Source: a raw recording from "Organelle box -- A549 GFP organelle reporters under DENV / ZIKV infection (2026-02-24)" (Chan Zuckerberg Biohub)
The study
Live A549 human lung adenocarcinoma cells, each well carrying one GFP-tagged organelle marker, are imaged in 3D every 6 h on a spinning-disk confocal, in two uninfected wells, a Dengue-virus well and a Zika-virus well.

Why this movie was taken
It is one of many fields in a systematic collection comparing organelles across these conditions; it was not picked for what it shows and may be uneventful. This field is from Zika well D1; nine Zika fields have this marker, with uninfected (A1, B1) and Dengue (C1) fields for comparison. Two grey panels show the same field: left, GFP-tagged MAP4, a microtubule marker (maximum projection, possibly not the cells' whole depth; gamma 0.7, brightest parts can saturate); right, label-free phase, one plane. Scale 0.352 µm per pixel. Only 4 frames, at 0, 6, 12 and 18 h after the first; filming began a few hours after virus was added, dose not given. No channel reports which cells are infected. Cells may move, divide or detach unseen between frames. Bleaching, drift and focus are uncorrected; fields of one well may overlap and are not independent replicates.

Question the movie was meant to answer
Do the microtubule marker's pattern, cell shape or cell number change over 18 h in a Zika-virus well, and how does this compare with the uninfected and Dengue wells?

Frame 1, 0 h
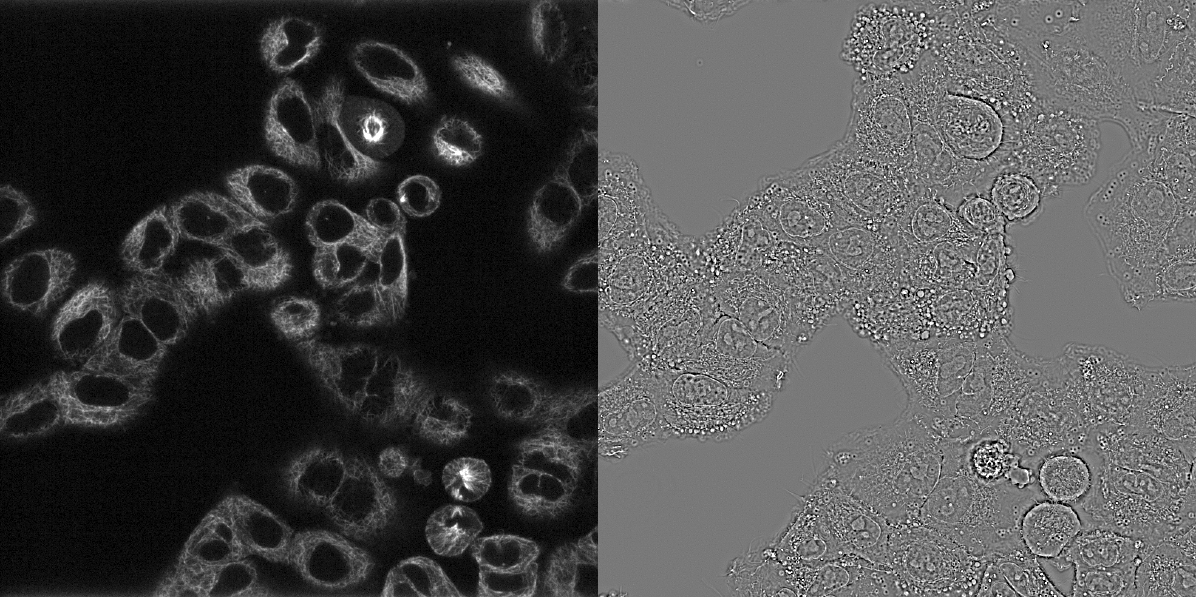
A549 cells are epithelial tumour cells that grow as cohesive islands. Their microtubules are dynamic tubulin polymers that carry cargo, position the ER and nucleus, and rebuild into a spindle at division. MAP4 binds along the lattice and stabilises it, so its GFP signal reports polymer plus a soluble pool. Zika replicates on ER membranes; in A549 cells themselves, as in neural progenitors, it has been reported to cluster its replication sites on one side of the nucleus and condense microtubules into a cage around both by about 24 h [PMC13288479]. The movie can test whether anything similar, or rounding and cell loss, appears here, though it cannot show which cells are infected.

A few hours after virus addition, most cells hold an ordinary interphase array: fine filaments wrap dark, MAP4-excluding nuclei and fan into the cytoplasm. The culture is cycling: one large rounded cell has concentrated MAP4 on a compact spindle, its ring form perhaps a pole-on view, amid a diffuse cytoplasmic haze, consistent with reduced MAP4 binding in mitosis. Two adjoining round cells with coarse radial bundles are probably recent daughters not yet respread. Two small, touching round cells at an island edge have rim-like arrays, one with a bright MAP4 focus facing its partner; they may be another daughter pair or poorly attached cells. A shrunken granular cell beside fragments is probably dying. None of this is specific to Zika, so this frame serves as the baseline.

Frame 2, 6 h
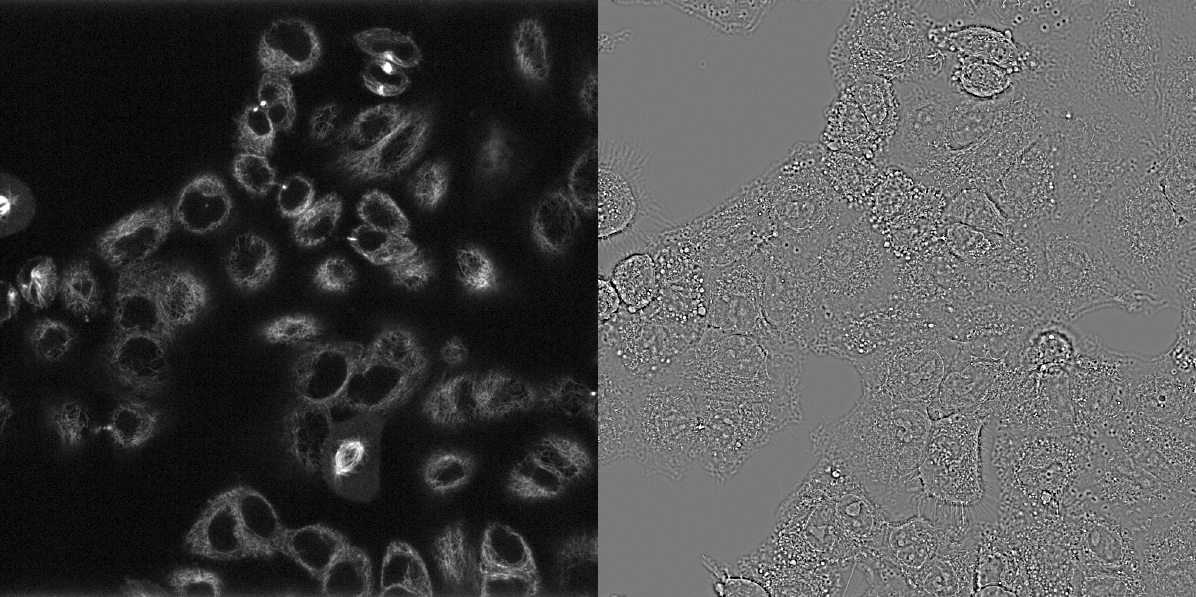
The culture is still dividing and spreading, with no sign of a Zika-specific change. Two cells have condensed MAP4 onto spindles within hazy cytoplasm, one at the field edge and one among flat neighbours, its margin pulled in and trailing retraction fibres. Two touching round cells at the field edge carry the same coarse radial bundles as the earlier daughter pair, so they have probably just divided. Elsewhere about five contacts between adjoining cells carry intense MAP4 spots or short rods, some clearly paired, probably the bundled microtubules of intercellular bridges flanking the midbody, where daughters have not yet completed abscission. The earlier spindle cell has left mitosis or moved; two interphase cells lying together near its site may be its daughters.

Meanwhile cells have spread into the open space, so cell-free ground falls from about 24% to 15% of the field. Beside the small hole that remains, one cell is rounded, granular and poor in MAP4, probably dying; it could be the shrunken cell seen earlier, moved, or a new loss. Many arrays look like compact caps over or around nuclei, yet phase shows broad, flat cells, so a shift in sampled depth probably explains this better than collapse or a viral cage. The earlier small round edge cells are no longer recognisable there; respreading, movement and detachment all remain possible.

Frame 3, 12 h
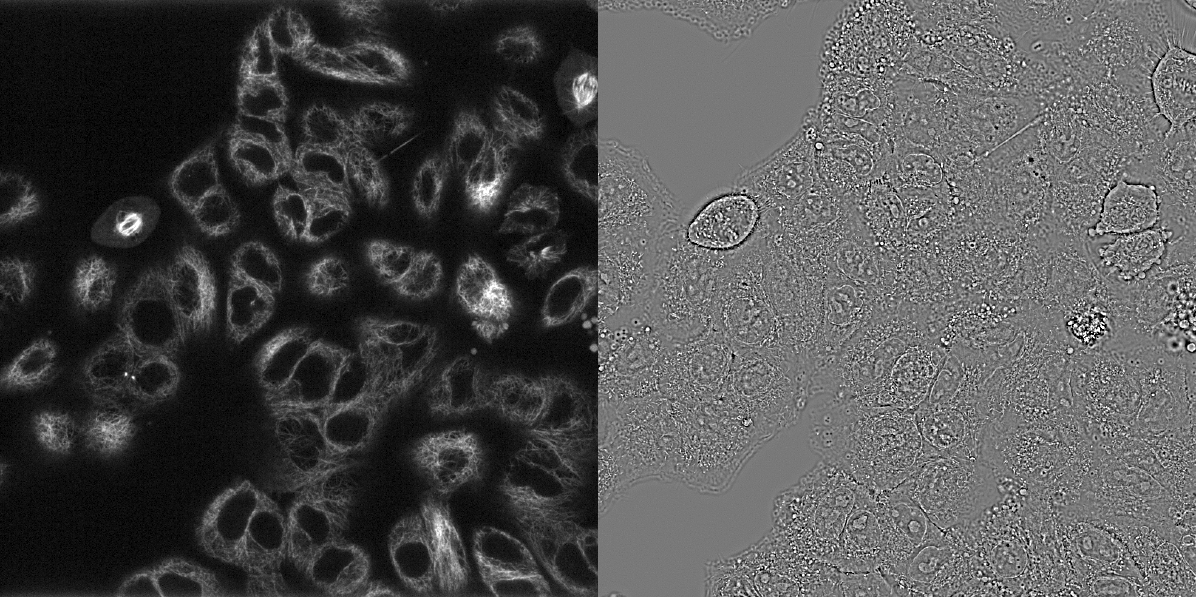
The culture keeps dividing and spreading while a few cells die. Two cells hold MAP4 on spindles within rounded, hazy cytoplasm, one at the island edge. Two abutting cells with ruffled margins and radial arrays look like recent daughters respreading. Most intense contact spots have gone, which fits completed abscission; one clear pair remains. Cells have closed the small hole in the sheet, leaving about 12% of the field open.

Two coarse granular clumps are now conspicuous, both near round MAP4-containing bodies, probably apoptotic. One lies close to where a rounded granular cell sat at 6 h, so it is probably the same death carried further rather than a new onset. Whether virus, crowding or failed division killed these cells is unknown.

A few interphase cells carry dense MAP4 on one side of the nucleus, and some nuclei are indented, with filaments in the concavity. Zika cages reported in A549 cells are also built around clusters on one side of the nucleus [PMC13288479], so this deserves notice. Yet one dense patch abuts a dead clump, indented nuclei were already present earlier, and overlapping cells or an ordinary centrosomal array could explain it. The broader arrays elsewhere support the earlier depth explanation over collapse.

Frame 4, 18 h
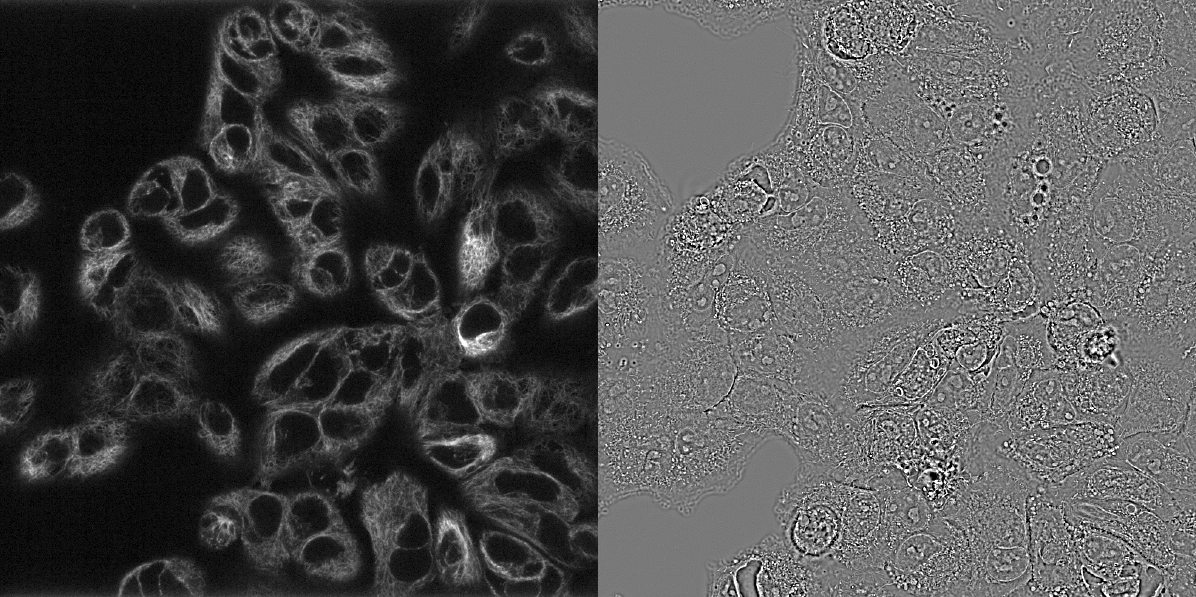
The sheet still holds together, but more of its cells look stressed or crowded, and no clear spindle remains in view. Loss of the two 12 h spindles fits completed division, though one snapshot cannot show that cycling has slowed. The ruffled pair is no longer distinct, consistent with respreading, while the island margins have advanced little: open ground is still about 10%.

Beside the earlier dead clump, a cell now squeezes dense MAP4 into a crescent against a large MAP4-free space. Phase shows textured, nucleus-like material in that space, so it is more likely a displaced nucleus than an empty vacuole, and many other round dark spaces are also nuclei. Phase does show new smooth vesicles elsewhere, and a few featureless, sharply bounded pockets that could be large vacuoles or fluid-filled gaps between cells. Zika causes ER-derived vacuolation in other cell types [PMC6971992], but stress or crowding could do this too. Some cells at the island margin have rounded or piled up on neighbours. One small round cell with a coarse radial array is nested against others: a recent daughter, an engulfed cell or merely overlapping. A new granular clump with ragged MAP4 fragments suggests another death.

Most cells keep filamentous arrays, without widespread unmistakable cages or obvious mass loss. Nothing here marks infection, so the stress cannot be attributed to Zika.

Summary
A549 cells continually rebuild their microtubules: interphase filaments that organise the cytoplasm give way to a spindle at division, then regrow as daughters respread. GFP-MAP4 follows this polymer. At 0 h most cells hold filamentous arrays around dark nuclei; one is in mitosis, two round neighbours are probably recent daughters, and one shrunken cell is probably dying. By 6 h the islands have spread together, two cells carry spindles, about five contacts carry bright spots, probably intercellular bridges, and a rounded granular cell is probably dying. By 12 h the remaining small hole has closed and most bright spots have gone, consistent with abscission. Two more spindles show that division continues, while granular clumps show that scattered death, present from the start, goes on. At 18 h no clear spindle is visible, another probable death appears, some margin cells round up, and one cell presses dense MAP4 into a crescent around a nucleus-like space. The sheet stays attached and mostly filamentous. Growth therefore continues through at least 12 h, with local stress becoming clearer late.

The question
In this field microtubule patterns change mainly with division, respreading and probably sampled depth; no widespread, unmistakable cage or loss of arrays develops. That is notable because a cage was reported in most Zika-infected A549 cells by 24 h in another study [PMC13288479], but dose, infected fraction and exact timing are unknown here, and ordinary MAP4 arrays already ring the nucleus. Cell shape changes as islands spread between 0 and 12 h; rounding and bounded pockets are more evident at 18 h. Cell number does not visibly collapse: cell-free ground falls from 24% to 15, 12 and 10%, and a rough count by eye of MAP4-outlined cells rises from about 50 to about 70, though overlap, movement and unseen detachment make this approximate.

The fields compared give no clear Zika effect. Open ground falls from 28 to 17% in a second Zika field, from 25 to 6% and 28 to 11% in two Dengue fields, and from 28 to 11% and 24 to 0% in two uninfected fields, so the ranges overlap. Filamentous perinuclear arrays, bright paired spots and granular clumps all occur in uninfected fields as well. Spindles persist at 18 h in the second Zika field, so their absence here is not a well-wide arrest. With one or two fields per well and no infection marker, a modest effect remains possible.

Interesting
1. About five contacts carry bright MAP4 spots at 6 h, against about one at 0 or 12 h. A partly synchronous wave of division, perhaps from plating or medium change, could explain this, as could transiently slow abscission or chance in so few events. Similar pairs appear in uninfected and Dengue fields, so they need no viral cause. Confidence is moderate that they are bridges, low on timing. Imaging every 5–10 min with a midbody marker in all wells would separate these.

2. At 12 h a long, straight MAP4-containing process runs beyond a cell and has a match in phase. It could be a stretched division bridge, a retraction fibre or a microtubule-containing tunnelling nanotube. Confidence is good that it is real, low on identity. Fast 3D imaging with membrane, actin and midbody markers could show its origin and any cargo.

3. At 18 h round profiles nest within neighbours, some arrays enclose several dark spaces, and phase shows a few featureless, sharply bounded pockets. Cell-in-cell invasion, multinucleation, vacuoles or gaps between crowded cells are possible; confidence is low. Similar pockets occur in a Dengue field at 18 h, and gaps between cells look alike in an uninfected field at 6 h. DNA, membrane and lysosome labels, plus viral envelope or double-stranded RNA staining, would distinguish them and test whether infected cells are involved.

